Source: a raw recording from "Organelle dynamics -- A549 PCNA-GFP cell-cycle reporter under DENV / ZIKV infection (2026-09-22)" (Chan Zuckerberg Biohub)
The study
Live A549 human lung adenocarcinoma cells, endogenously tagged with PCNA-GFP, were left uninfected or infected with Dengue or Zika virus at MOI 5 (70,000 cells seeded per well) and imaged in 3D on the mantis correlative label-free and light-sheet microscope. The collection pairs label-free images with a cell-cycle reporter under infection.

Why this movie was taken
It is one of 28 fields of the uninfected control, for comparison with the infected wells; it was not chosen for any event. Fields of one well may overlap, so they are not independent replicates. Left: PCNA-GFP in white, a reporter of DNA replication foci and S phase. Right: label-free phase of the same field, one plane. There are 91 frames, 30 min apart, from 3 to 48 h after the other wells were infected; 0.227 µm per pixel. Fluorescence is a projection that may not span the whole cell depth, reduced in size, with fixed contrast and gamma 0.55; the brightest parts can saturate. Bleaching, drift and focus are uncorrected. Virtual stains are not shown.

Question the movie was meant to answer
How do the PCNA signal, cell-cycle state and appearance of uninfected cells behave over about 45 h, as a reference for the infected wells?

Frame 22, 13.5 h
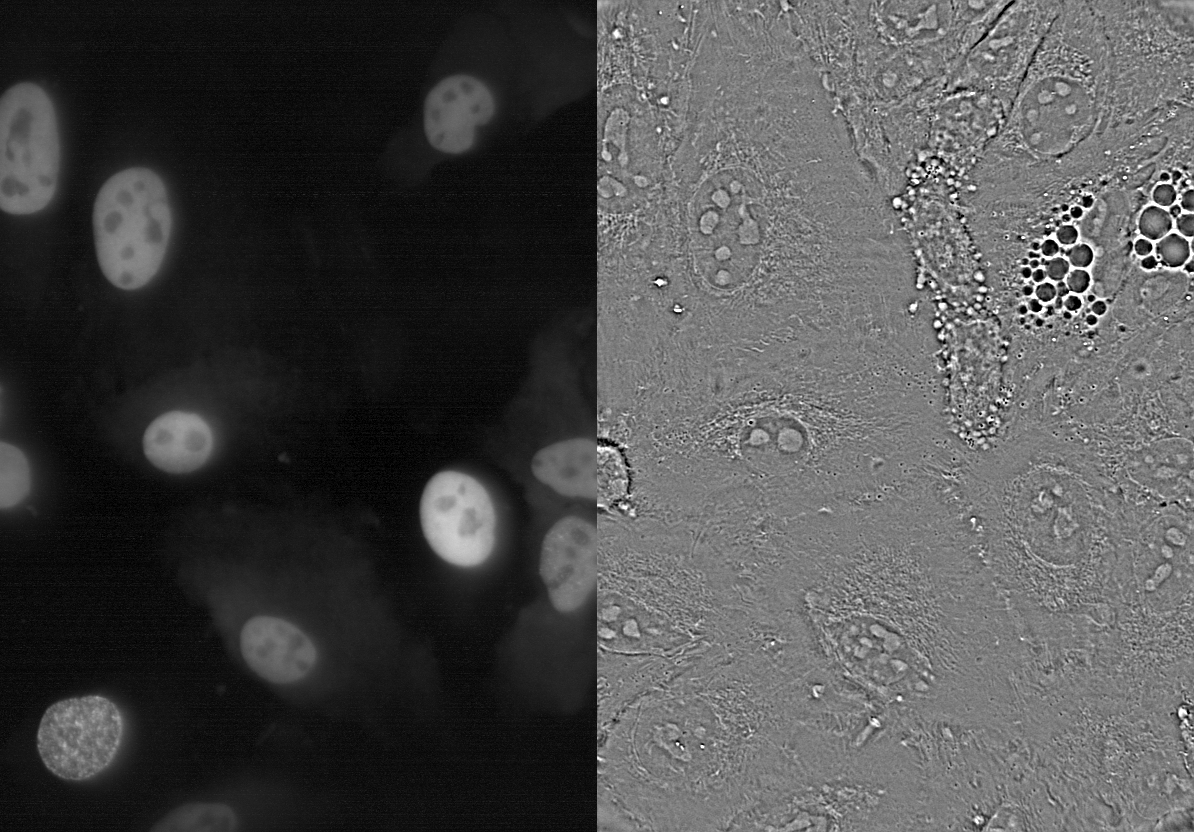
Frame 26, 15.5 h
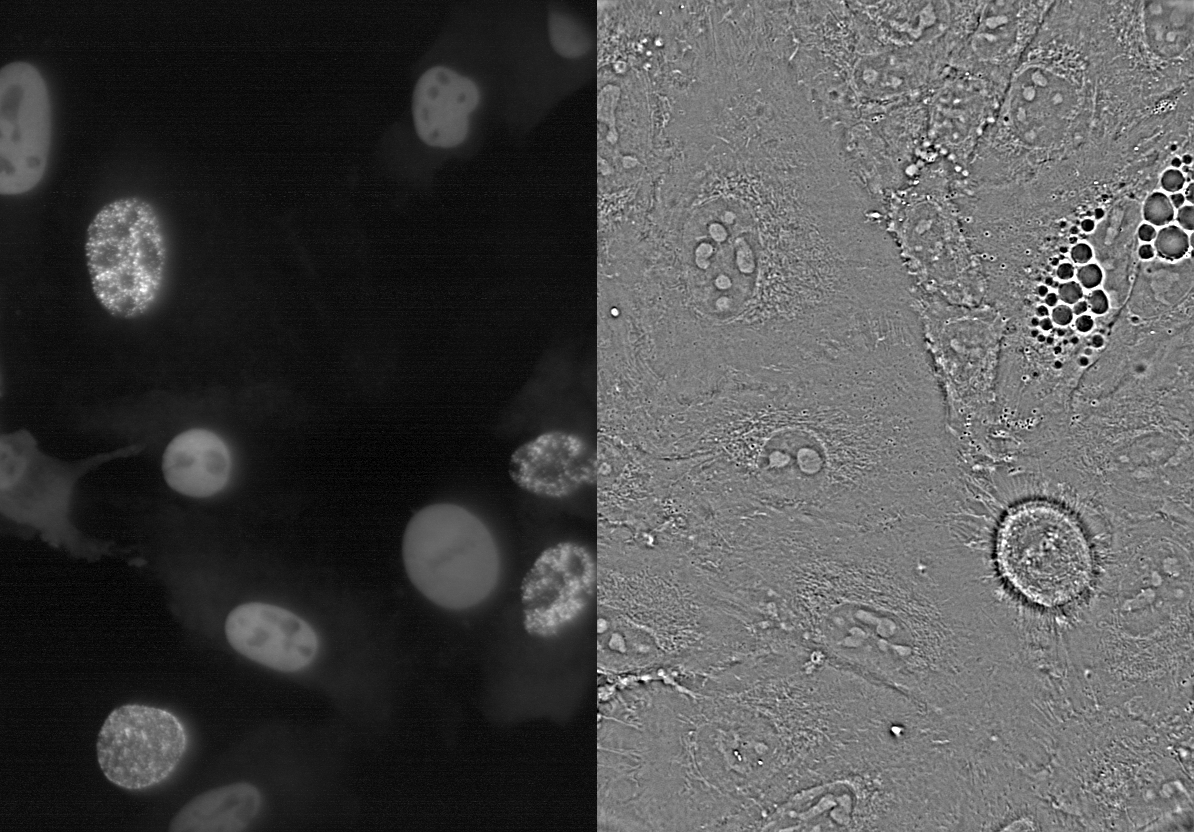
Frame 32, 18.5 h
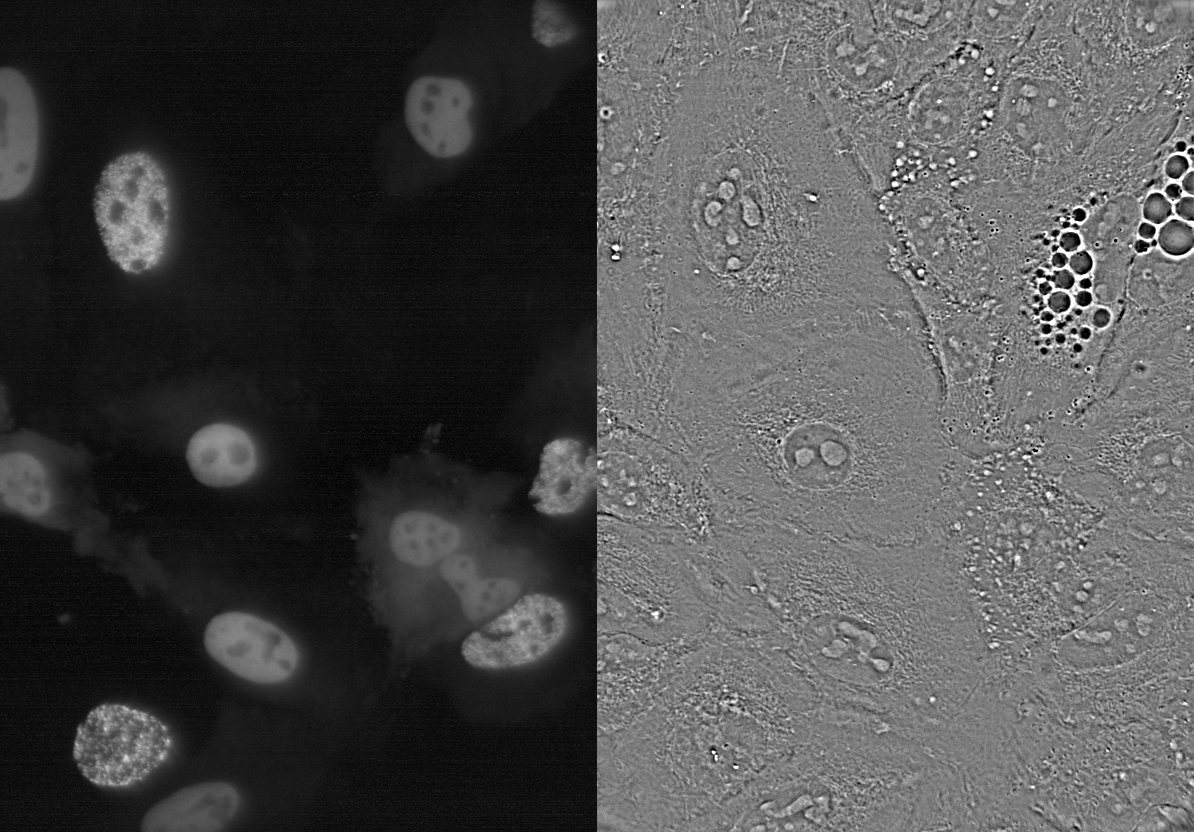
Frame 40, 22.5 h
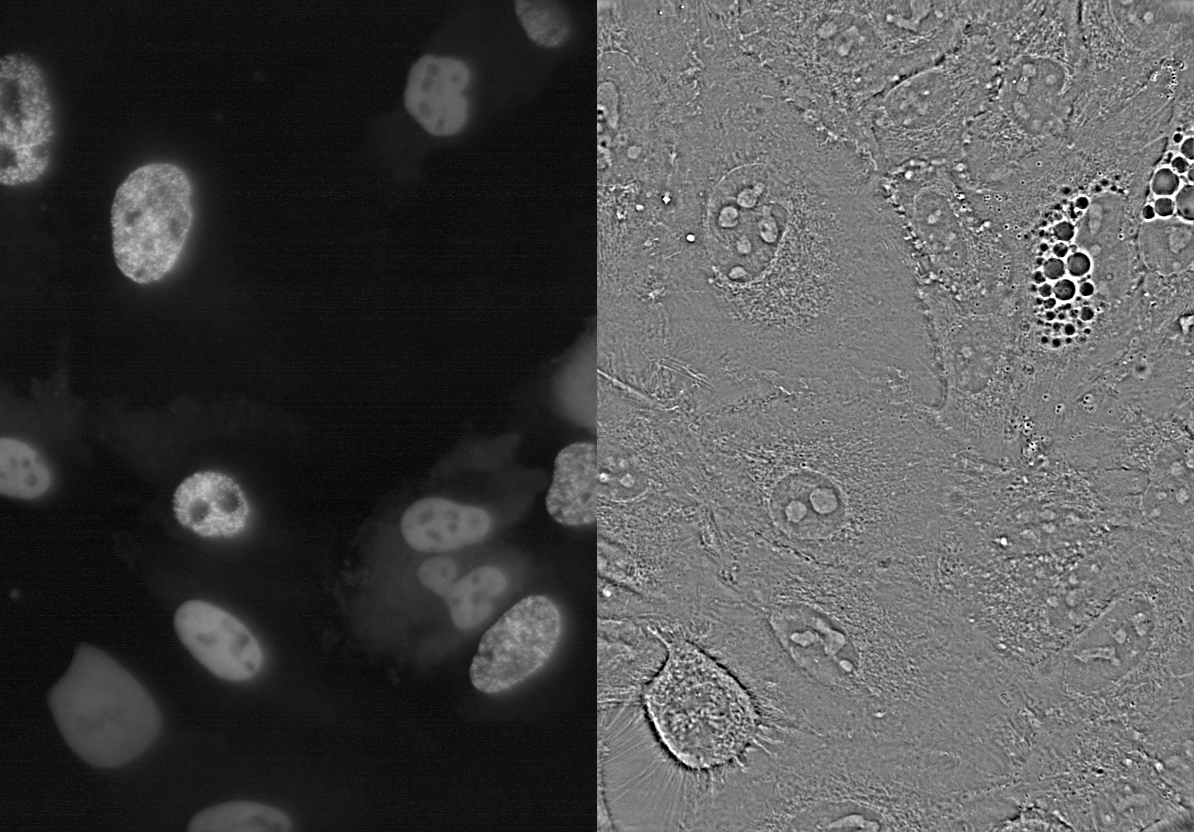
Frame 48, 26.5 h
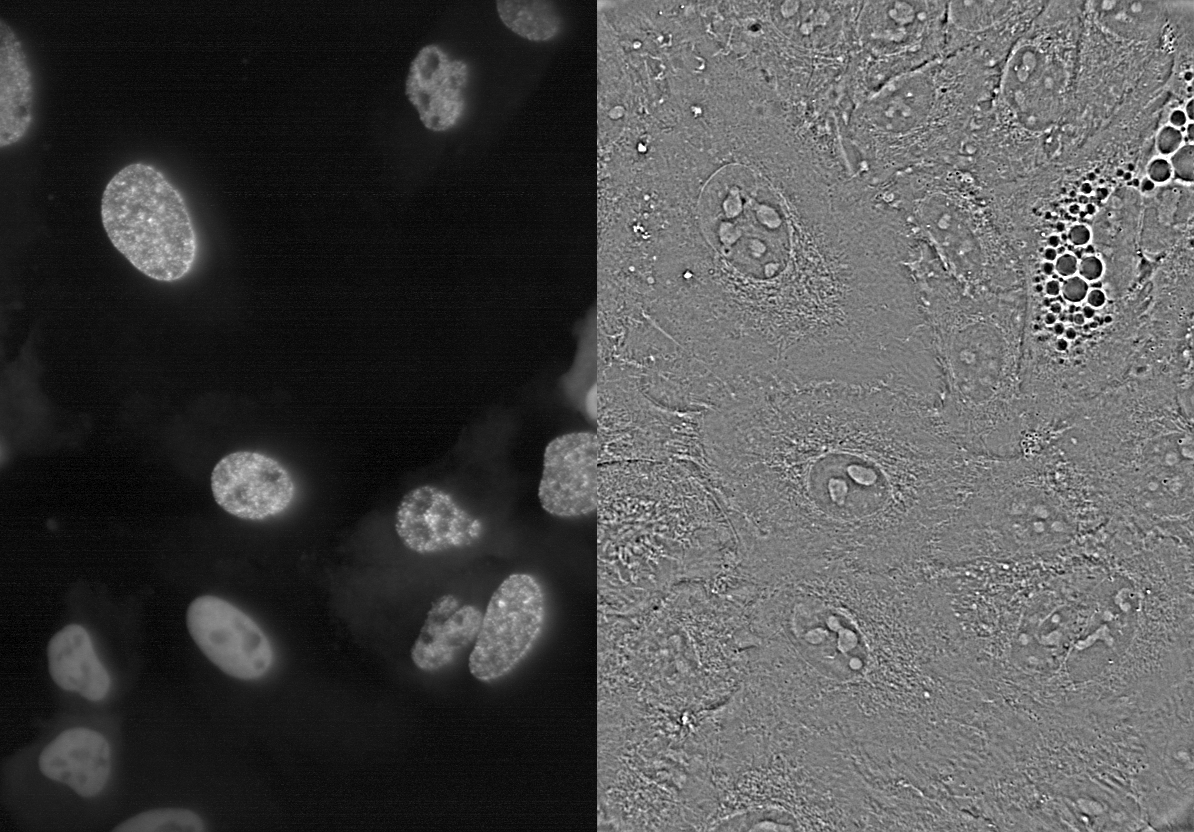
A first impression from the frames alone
The later sister replicates faster, so sister offsets shrink during S phase. Seen: marginal sisters start S about 1.5 h apart and finish about 0.5 h apart; lobed and rounded sisters start about 2.5 h apart and finish within about an hour or less, then enter mitosis about 0.5 h apart. In both pairs the late starter has the shorter S. Inference: a longer G1 could allow more origin licensing, PCNA or dNTP build-up, or growth, and so shorten S; alternatively late-replicating blocks are triggered by a shared timer rather than by finishing earlier blocks. Two pairs, 30 min sampling, and a fuzzy S onset leave chance possible.

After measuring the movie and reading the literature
Does the later sister cell replicate faster?
In one of the two cited sister pairs, the cell that began copying its DNA 2.5 hours late nearly caught up. Over 11 pairs, gaps narrowed by more than one 30-minute frame in 5, widened in 2 and stayed about the same in 4, so catch-up is not shown to be a rule.

The catch-up rule fails to reach significance on average, and blind scoring, which it needs, was not done. What survives is one pair.

A cell marks S phase by gathering PCNA into foci and leaves it when the signal turns smooth. The lobed and rounded daughters of the frame-26 mitosis begin S at frames 43 and 48 and finish at 75 and 76: a 2.5 h gap becomes 0.5 h, and they divide one frame apart. The other cited pair does not do this. The marginal sisters show clear foci at 23 and 25 and finish at 56 and 58, about 1 h apart at both ends; automatic texture scoring also finds no shrinkage.

I followed sisters through four more uninfected fields. Eleven pairs complete S in view. Of ten that start apart, 7 end closer, 2 are unchanged and 1 grows. Counting only changes above one frame, 5 of 11 shrink, 2 grow and 4 stay the same. The later sister's S is shorter by 0.8 h on average (sign-flip p=0.09; 0.17 without the discovery pair). One pair's kinship is inferred because it was born before filming; dropping it too gives p=0.31. In favour, 7 of 10 exceeds a chance expectation of 3.9 (one-sided P=0.04), and a slope fitted after the fact has p=0.02, or 0.09 after those exclusions. Against it, there is no graded dependence: sisters 11.5 h apart at entry finish 11.5 h apart, while a pair 0.5 h apart, whose birth is seen, ends almost 3 h apart.

The projection, bleaching and 30 min sampling can shift an onset or exit by about a frame, enough to make the marginal pair's claimed shrinkage but not a 2 h change. Projection depth could hide faint early foci. Ending at 48 h loses late, long S phases and so favours apparent catch-up.

The best-supported account is S-length scatter, 14.8 ± 1.2 h in these 22 cells, largely independent of G1, so gaps sometimes narrow and sometimes widen. A weak compensation in these cells is not excluded. Licensing, dNTPs, PCNA build-up and growth were not measured; a strict clock from birth is excluded by one pair.

The record has no paper. The nearest work, Chao et al. (PMC6423720), reports correlated sister durations but no correlation between sibling differences across phases. Only a small A549 departure would be new, and 11 pairs from one well cannot establish it. Blind scoring of all 28 control fields with the archive's lineage graph could.

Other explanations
1. Weak real compensation, longer G1 with slightly shorter S (about 22%). For: 7 of 10 shrink, mean -0.8 h; observed SD of S differences 3.2 frames against 0.58 from half-frame scoring jitter. Against: p=0.09, 0.17 or 0.31 depending on exclusions; no graded dependence (rho=-0.29, p=0.41); 23 to 23; G1-S over 22 cells p=0.13; published null.

2. Shared timer or sister communication at S exit (about 3%). For: 3 of 11 pairs go from 5 frames to 1 or less. Against: a strict timer is excluded by the 23-to-23 pair, and two pairs lose synchrony (1 to 5.5, 0 to 4).

3. Measurement artefact as sole cause (about 5%): early foci missed in a late, lobed or overlapped nucleus, or non-blind eye scoring. For: onset is gradual in the marginal pair. Against: most onsets jump from texture about 0.045 to 0.10-0.15 in one frame. Where both sisters could be scored automatically (marginal pair; field 0046 pair 3 to 2), automatic offsets were 0 to 2 and 3 to 3, i.e. no shrinkage in either.

4. Censoring, acting with any of these: a late sister with long S runs past frame 91 and is lost, which favours apparent shrinkage. Two pairs near completion (main about 58/68, exits 84/>91; field 0008 41/65, exits 69/>91) had lost at most about 2 and 1 frames by the end. Adding them gives p=0.05 at the bound most favourable to catch-up and 0.13 otherwise.

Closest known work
Nearest: PMC6423720 (Chao et al. 2019), passages opened in checks. Same: live single-cell G1, S, G2 durations and the sibling-difference test. It reports correlated sister durations but no correlation between sibling differences for any pair of phases (text cites Appendix Fig S11A, not viewed), and no strong or significant G1-S correlation in unperturbed cells. Positive G1-S coupling appears in daughters of DNA-damaged U2OS mothers, the reverse sign. Differs: three other human cell types (RPE and U2OS named in passages read), 10 min sampling. Left as new: only whether A549 departs slightly from that null, which 11 pairs cannot decide.

PMC5464964 (Zerjatke et al. 2017, passages opened): endogenous PCNA reporter; sisters often differ in G1 length; no sister S-offset analysis in passages read.

PMC9139170 (S-duration review, passages opened): S duration varies; no sister catch-up in passages read.

PMC5077699 (Araujo et al. 2016, queried): no match to the words searched; abstract concerns mitosis.

PMC6449696 and PMC6782112: not opened, search openings only.

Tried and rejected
Tests needed: (a) blind scoring of onset and exit: not done, I scored by eye knowing the kinship; (b) a larger set of pairs: run, 11 pairs, not significant for the mean; (c) finer sampling: impossible, 30 min frames; (d) S length against G1: run, p=0.13; (e) S length against nuclear PCNA at S entry: not run; (f) sisterhood check: run, one pair remains inferred.

Automatic tracking failed on touching or very bright nuclei (field 0046 tracks 2, 3, 6, 8; field 0028 tracks 6, 8, 9, 10), so these pairs were scored by eye. Rejected: strict timer from birth (23 to 23); 'late starter always has shorter S' (field 0046, starts 0.5 h later, S 2.25 h longer). Excluded as incomplete: main onset 49/76; main about 58/68; field 0008 41/65 and 55/never; field 0112 71/90. Infected wells not scored.

